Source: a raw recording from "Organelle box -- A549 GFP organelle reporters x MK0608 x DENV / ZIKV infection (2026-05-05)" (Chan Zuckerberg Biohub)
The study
Live human A549 lung adenocarcinoma cells carry one GFP organelle marker and one mCherry virus reporter. Wells combine MK-0608, an inhibitor of viral genome replication, or its solvent DMSO with no infection, dengue (DENV) or Zika virus. Imaging is by spinning-disk confocal.

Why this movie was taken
It is one of 16 fields of the uninfected, DMSO (vehicle) well; with this marker, uninfected cells in 30 µM MK-0608 (well C3) were also filmed. Nobody chose it for what it shows. Top left: GFP-TOMM20, mitochondrial outer membrane, a maximum projection that may not span the cells' whole depth. Top right: label-free phase, one plane. Bottom left: mCherry pAL40, a DENV infection sensor; from general knowledge, such sensors sit in the endoplasmic reticulum and enter the nucleus once viral protease cuts them. Bottom right: merge, GFP green, mCherry magenta. Only 4 frames, at 0, 6, 12 and 18 h after the first; cells can move, divide or detach unseen between them. 0.353 µm per pixel. Fluorescence is reduced in size, gamma 0.7, fixed contrast; bright parts can saturate. Bleaching, drift and focus are uncorrected. Fields may overlap.

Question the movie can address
What do the mitochondria, the sensor and the cells look like without virus or drug, and does anything change over 18 h?

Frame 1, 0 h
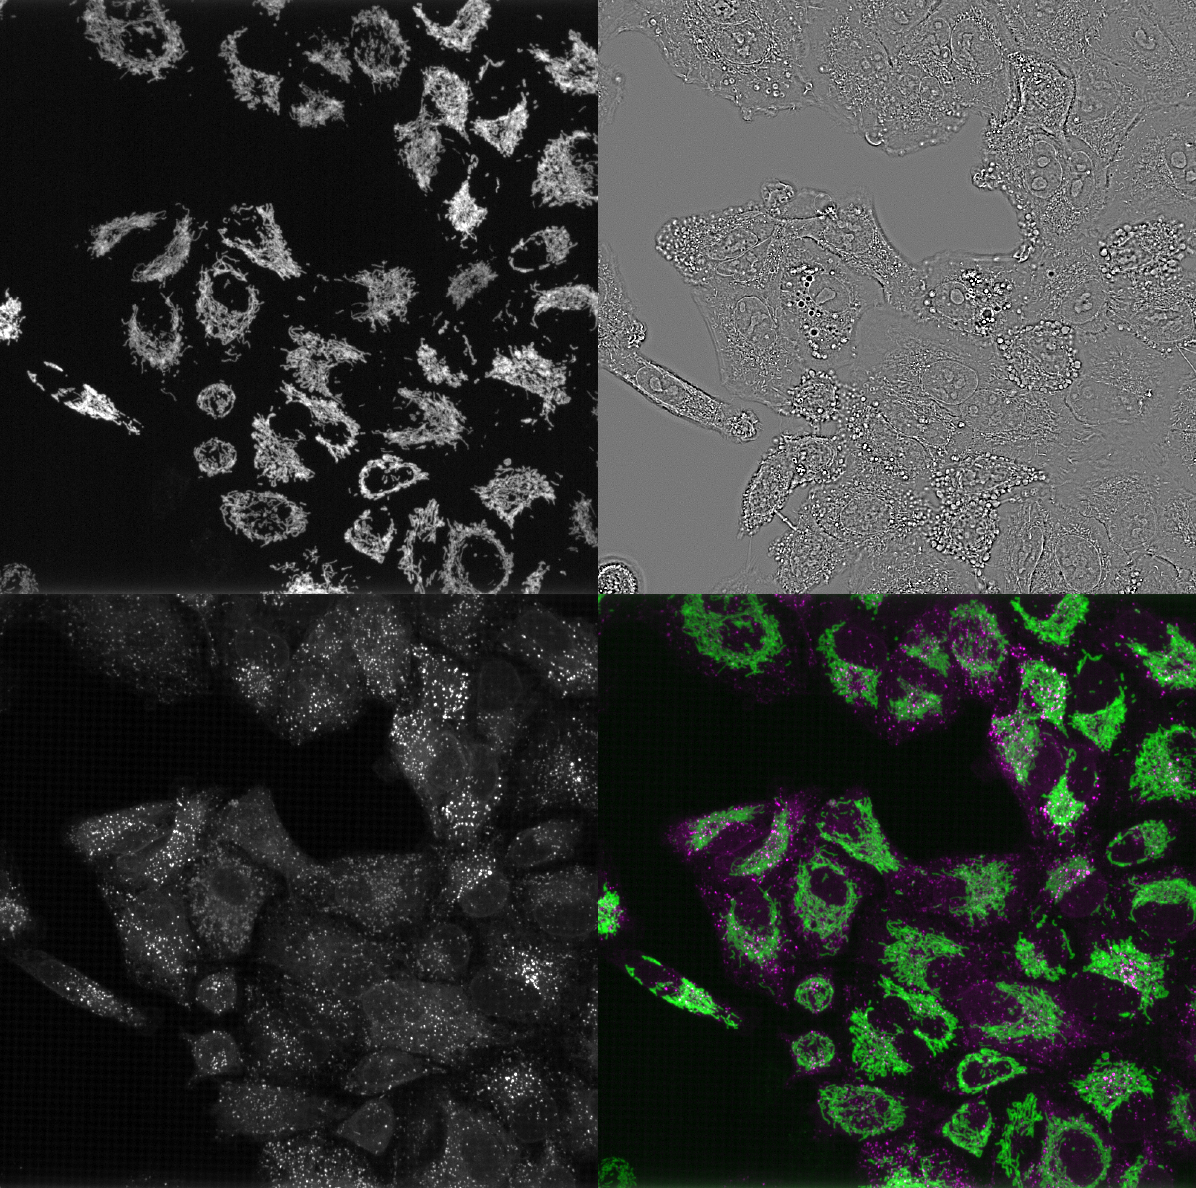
These A549 cells, an epithelial line from a lung adenocarcinoma, form a patchy sheet with open gaps covering about a quarter of the field, and with neither virus nor drug they give the baseline for the study. GFP-TOMM20 sits in the mitochondrial outer membrane, so it traces a network that constantly fuses, divides and moves along microtubules, supplying ATP and also supporting innate antiviral signalling. The pAL40 sensor should stay outside the nucleus until dengue protease cuts it; here it tests how quiet it stays without that protease.

Most cells keep a dense network of thread-like mitochondria around or to one side of the dark nucleus, with only scattered threads in the thin outer cytoplasm, so there is no widespread fragmentation. Two small, compact neighbours hold theirs in matching tight shells about 14 µm across. They carry similar sensor levels, are covered in small round bodies that look like surface blebs, and seem joined by a thin strand, so they may be daughters of a recent division, although that division was not filmed. A spindle-shaped cell at the sheet's edge packs its mitochondria along its length.

The sensor gives a dim haze plus bright puncta whose number varies between cells. A few nuclei carry a faint, even signal, but none stands out strongly. The puncta may be sensor aggregates or mCherry in lysosomes, where it can be clipped from its partner and still fluoresce (PMC3931630). Expression is uneven: phase shows cells beside the lower gap with almost no signal from either marker, and a rounded cell there, dividing, detaching or not yet spread, has mitochondrial signal but hardly any sensor. Many other cells are granular or blebbed, and two hold large vacuole- or droplet-like bodies, so the uninfected baseline is itself varied.

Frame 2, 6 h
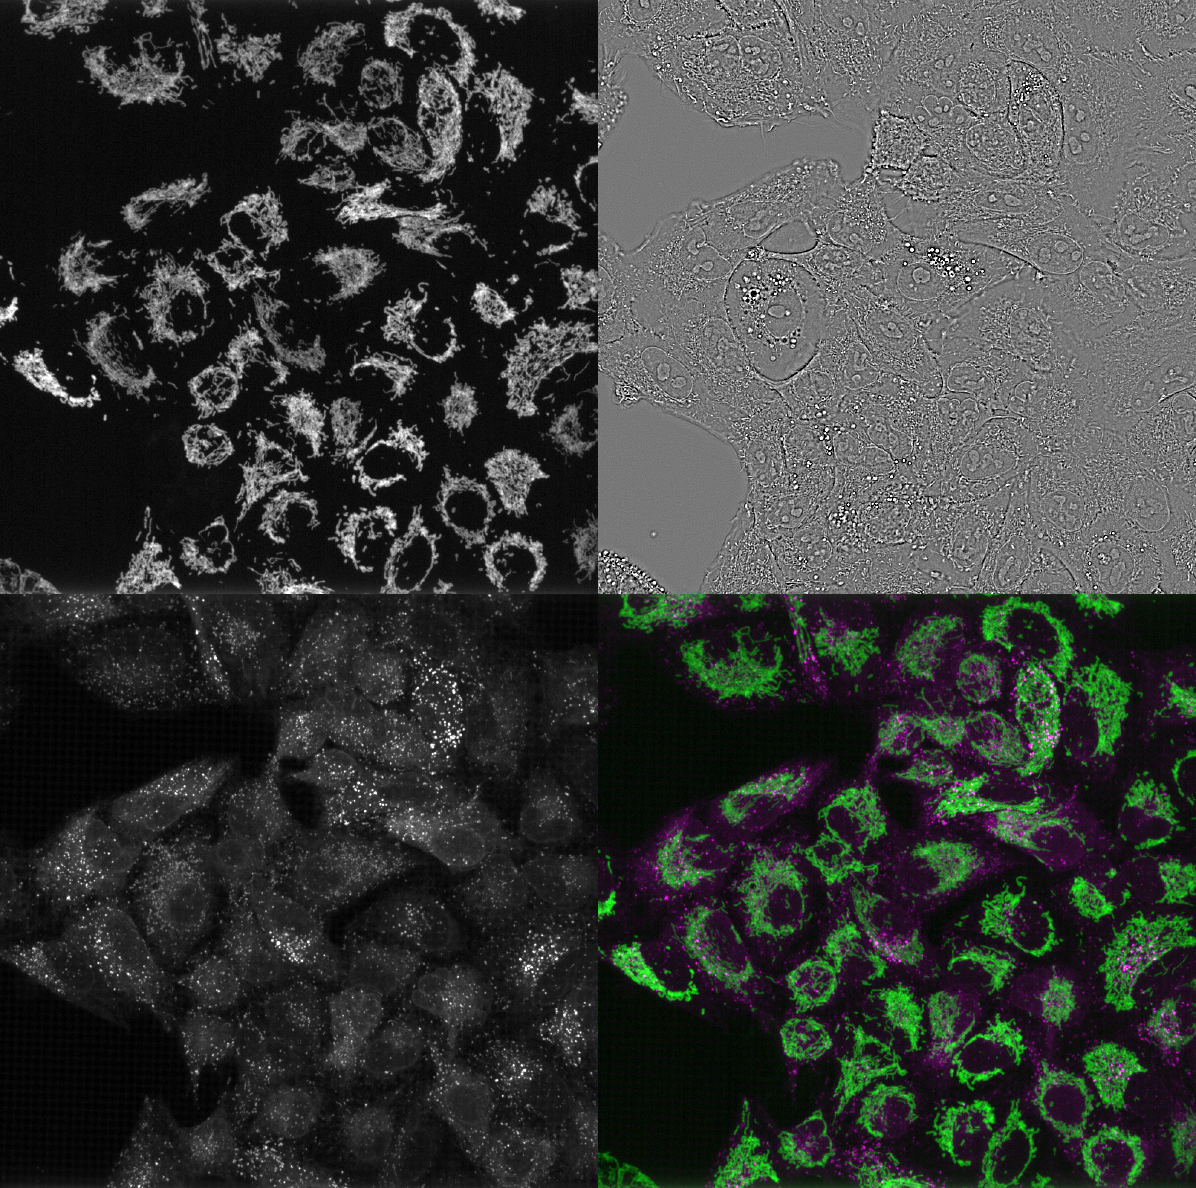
Uninfected A549 cells are spreading and crawling into the free space, as an epithelial line does while its sheet still has gaps. Open area falls by about half, mostly because cells from the upper and central groups have met across the narrow end of the large gap; the lower gap shrinks much less. The spindle-shaped cell at the edge appears to have shortened and broadened against its neighbours. Actin-driven protrusion probably powers this. New cells could have come from migration or from unseen divisions.

Mitochondria move with their cells and stay thread-like, many now curving around nuclei or drawn out along stretched cells, so this remodelling happens without general fragmentation. The two compact cells are flattening: their blebs have largely gone and their shells have widened from about 14 to 16-17 µm. That fits daughters spreading again after division better than dying cells. The rounded cell by the lower gap has probably spread as well, since a broad, still granular, sensor-poor cell now lies where it was.

Phase shows fewer granules and surface blebs in most cells, perhaps recovery from handling, though two cells newly filling the end of the upper gap are still rough. Two cells still hold their large droplet-like bodies. The sensor stays punctate, with no strongly bright nuclei, consistent with the absence of viral protease; the cell lining the lower gap still shows neither marker and cannot report either way. In the upper cell with the largest sensor puncta, a straight line about 7 µm long is now visible across the nuclear region, possibly a fold or a boundary between two nuclei.

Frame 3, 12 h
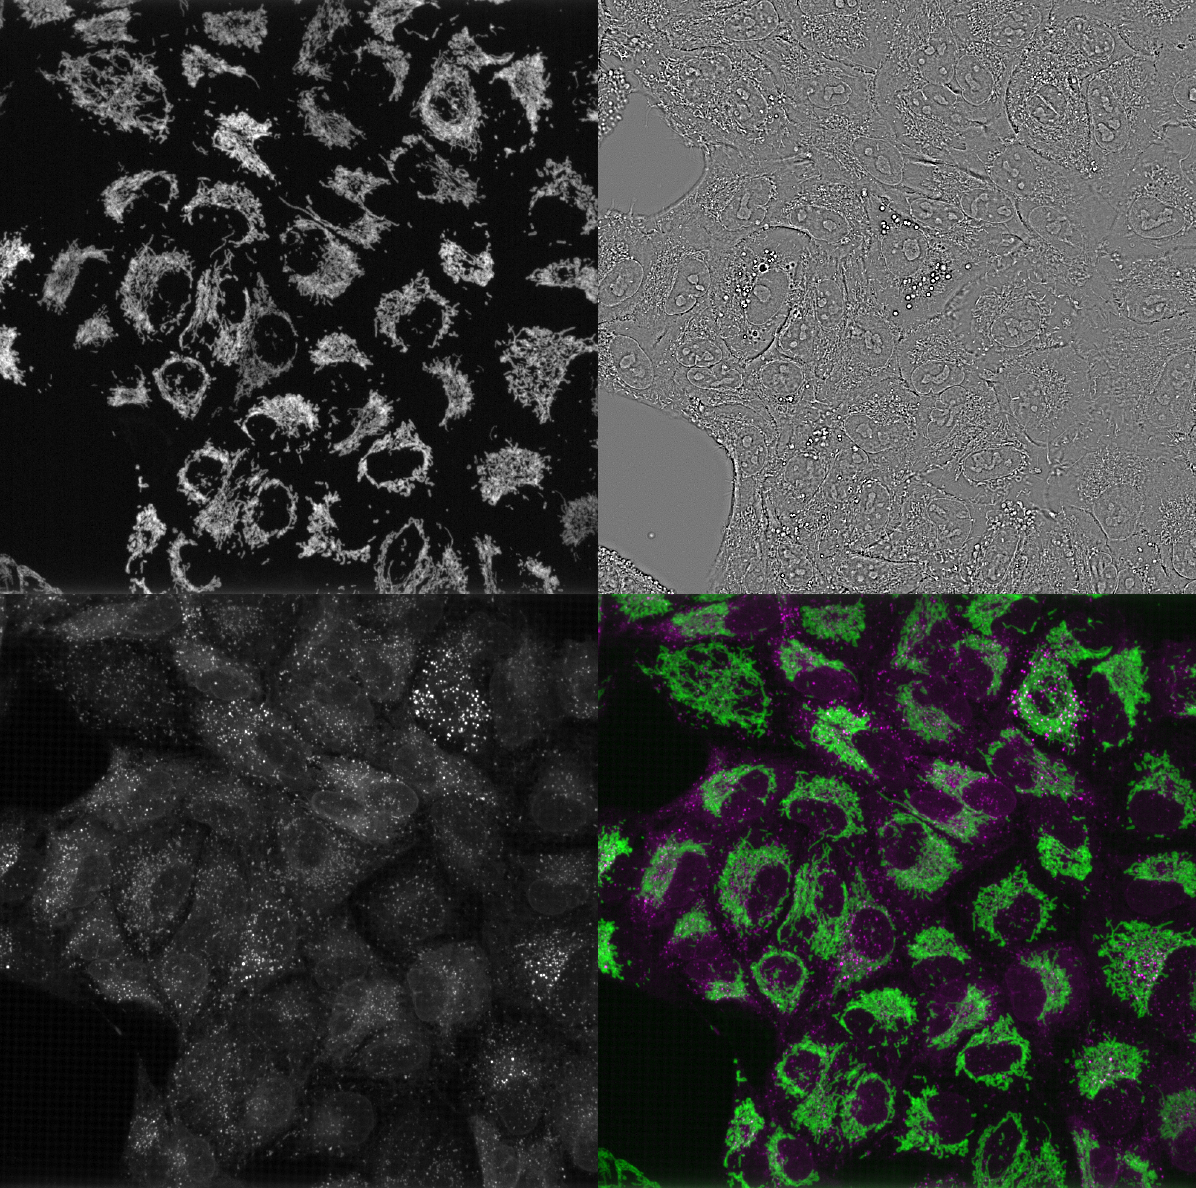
The A549 sheet is closing its upper gap: cells from above and from the central group now meet along most of that opening, leaving a small, smooth-edged bay of roughly 1,000 µm², about a third of its area six hours earlier. The lower gap has barely changed, so closure is uneven. Crawling and spreading probably drive it, with unseen divisions perhaps adding cells; the smooth margins could reflect actomyosin tension. The cell lining much of the lower gap shows almost no signal from either marker, so only phase reveals the true edge there.

Mitochondria are redistributed as cells change shape. One large cell by the upper gap, in which phase shows two nuclei, has spread its network from a one-sided crescent into a mesh across the nuclear region, while narrow cells in the centre align long threads along their length. The two compact cells have probably flattened fully, because the nearest cells now carry open perinuclear rings instead of tight shells; there is still no general fragmentation.

The sensor's bright puncta are about half as dense across the sheet as at the start, yet the diffuse haze has not dimmed, so bleaching alone is unlikely; storage or turnover may be changing, although focus could contribute. One upper cell keeps large puncta, and phase shows a straight seam about 11 µm long between the two halves of its nuclear region, longer than before. Faint rims around some nuclei fit sensor in the nuclear envelope, which is continuous with the ER, and no nucleus stands out strongly. Both droplet-laden cells persist, so their droplets are compatible with survival.

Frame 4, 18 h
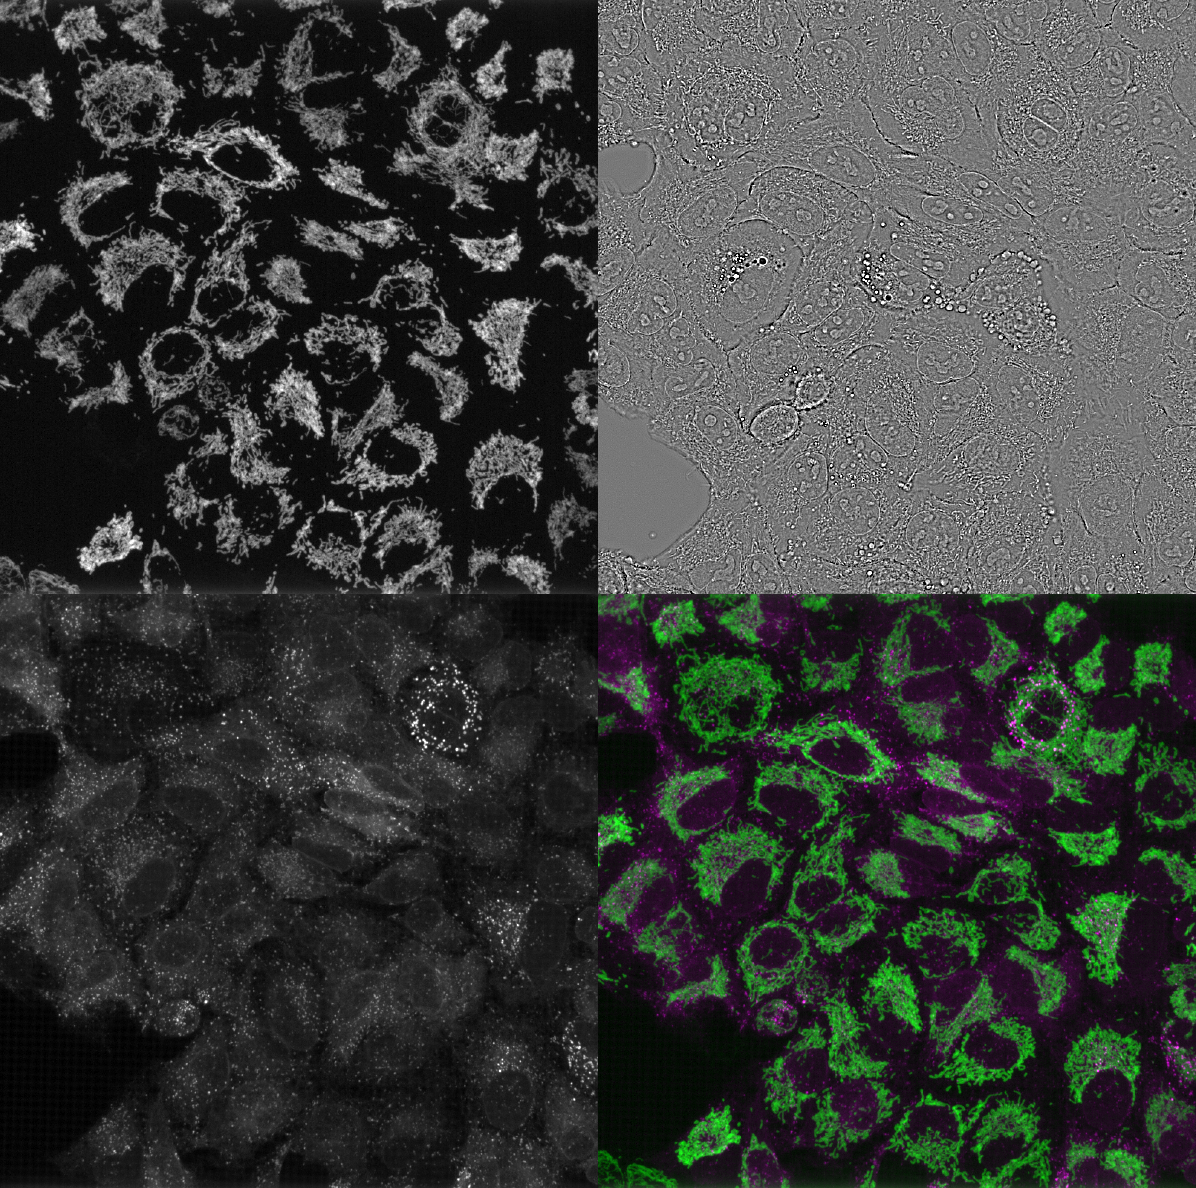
The A549 sheet keeps closing its gaps: the upper bay has shrunk to a small notch, and the lower opening, nearly static over the previous six hours, has lost about 40% of its area. Crawling and spreading probably drive this, but spreading alone is not enough: visible nuclei have risen from roughly 40 at the start to roughly 60, while covered area grew only by about a quarter, so cells must have divided or moved in from outside.

Beside the lower gap two small rounded cells now touch, as daughters do just after division. Their mitochondria are curled and similarly dim in both cells, about half as bright as in the compact pair at the start, perhaps because rounded cells extend beyond the projection. Only one shows obvious sensor puncta, and mitosis itself went unseen, so two detaching cells remain possible.

Elsewhere mitochondria remain thread-like. The large binucleate cell near the upper gap has gathered its mesh into a rounder, denser network around its nuclei, so the open arrangement was temporary. The sensor-laden upper cell now rings its nuclear region with puncta. Its seam, now about 12 µm long, separates two D-shaped halves, each with a nucleolus; mitochondria run along it and a faint line of sensor follows it, as ER or nuclear envelope would. Two pressed-together nuclei or a deep nuclear fold would both fit.

Droplet-bearing cells persist, and a neighbouring group is now bordered by round bodies, either droplets or blebs. Bright sensor puncta have thinned further while the haze holds. No nucleus gains strong sensor signal, so the reporter stays quiet through 18 h in the cells that express it.

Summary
Uninfected A549 cells in DMSO spread into a nearly continuous sheet while their mitochondria follow each change in cell shape. TOMM20-marked mitochondria are normally positioned by the cytoskeleton and shaped by fusion and division. At 0 h the sheet was patchy and many cells carried surface granules or blebs. By 6 h most cells were flatter, with fewer of these, and had bridged the upper gap. By 12 h that gap was a smooth-edged bay, and by 18 h a notch, when the lower gap narrowed too; open area fell from about 24% to 4% of the field. Visible nuclei rose from roughly 40 to 60, more than the gain in covered area, so division or immigration added cells to crawling and spreading. Mitochondria stayed thread-like, mostly as perinuclear rings or one-sided crescents. Two compact, blebbed neighbours with matching mitochondrial shells flattened by 6 h, as recent daughters would. The pAL40 sensor remained a haze with puncta; bright puncta thinned by more than half, and no nucleus became strongly bright. A few cells carried almost no sensor, and at least one at the lower gap showed neither marker.

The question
Partly answered. Without virus or drug, mitochondria are filamentous and perinuclear, with no rise in short fragments over 18 h. The sensor is punctate; its diffuse signal in nuclei is roughly that of the surrounding haze and does not rise. The clearest changes are sheet closure and loss of bright sensor puncta. The haze does not fall with the puncta, so bleaching alone is unlikely, though focus could contribute. Two other fields of this well close their gaps and lose puncta similarly, and an already confluent field in MK-0608 also loses puncta, so gap closure is not required for the loss. Sensor-poor cells recur in those fields, so a dark nucleus there is not evidence of no infection. Six-hour gaps hide fission, fusion, divisions and deaths, and prevent confident tracking of most cells. TOMM20 shows shape, not membrane potential or respiration. Fields of one well are not independent replicates, and without an infected field the sensor's response cannot be calibrated here.

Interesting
1. One upper cell keeps large sensor puncta while neighbours lose theirs. A straight seam, visible from 6 h and about 7, 11 and then 12 µm long, splits its nuclear region into two halves, each with a nucleolus by 18 h; mitochondria run along it. It may be binucleate or have a deep fold, with impaired clearance or high sensor expression. The puncta and seam are clear, the link speculative: the other apparently binucleate cell, by the upper gap, has only fine, dim puncta. Test with DNA and lysosome dyes, z-stacks and faster imaging.

2. Two cells with large refractile bodies persist throughout, with thread-like mitochondria. These may be lipid droplets, and a tolerated metabolic state; persistence is fairly certain, identity is not. Droplet and endolysosome dyes would distinguish the options, and fatty-acid tracing would test use. This matters because dengue capsid protein accumulates on lipid droplets (PMC2760139).

3. Two small rounded cells touch at 18 h. Their mitochondrial signals are equally dim, as in daughters sharing one network, but only one has obvious sensor puncta, so I hold division loosely; detachment or death fits too, and unequal depth could explain the sensor difference. The compact pair at 0 h, matched in both markers and spreading afterwards, is the stronger case for division. Test with ten-minute imaging, a chromatin marker and a caspase reporter.

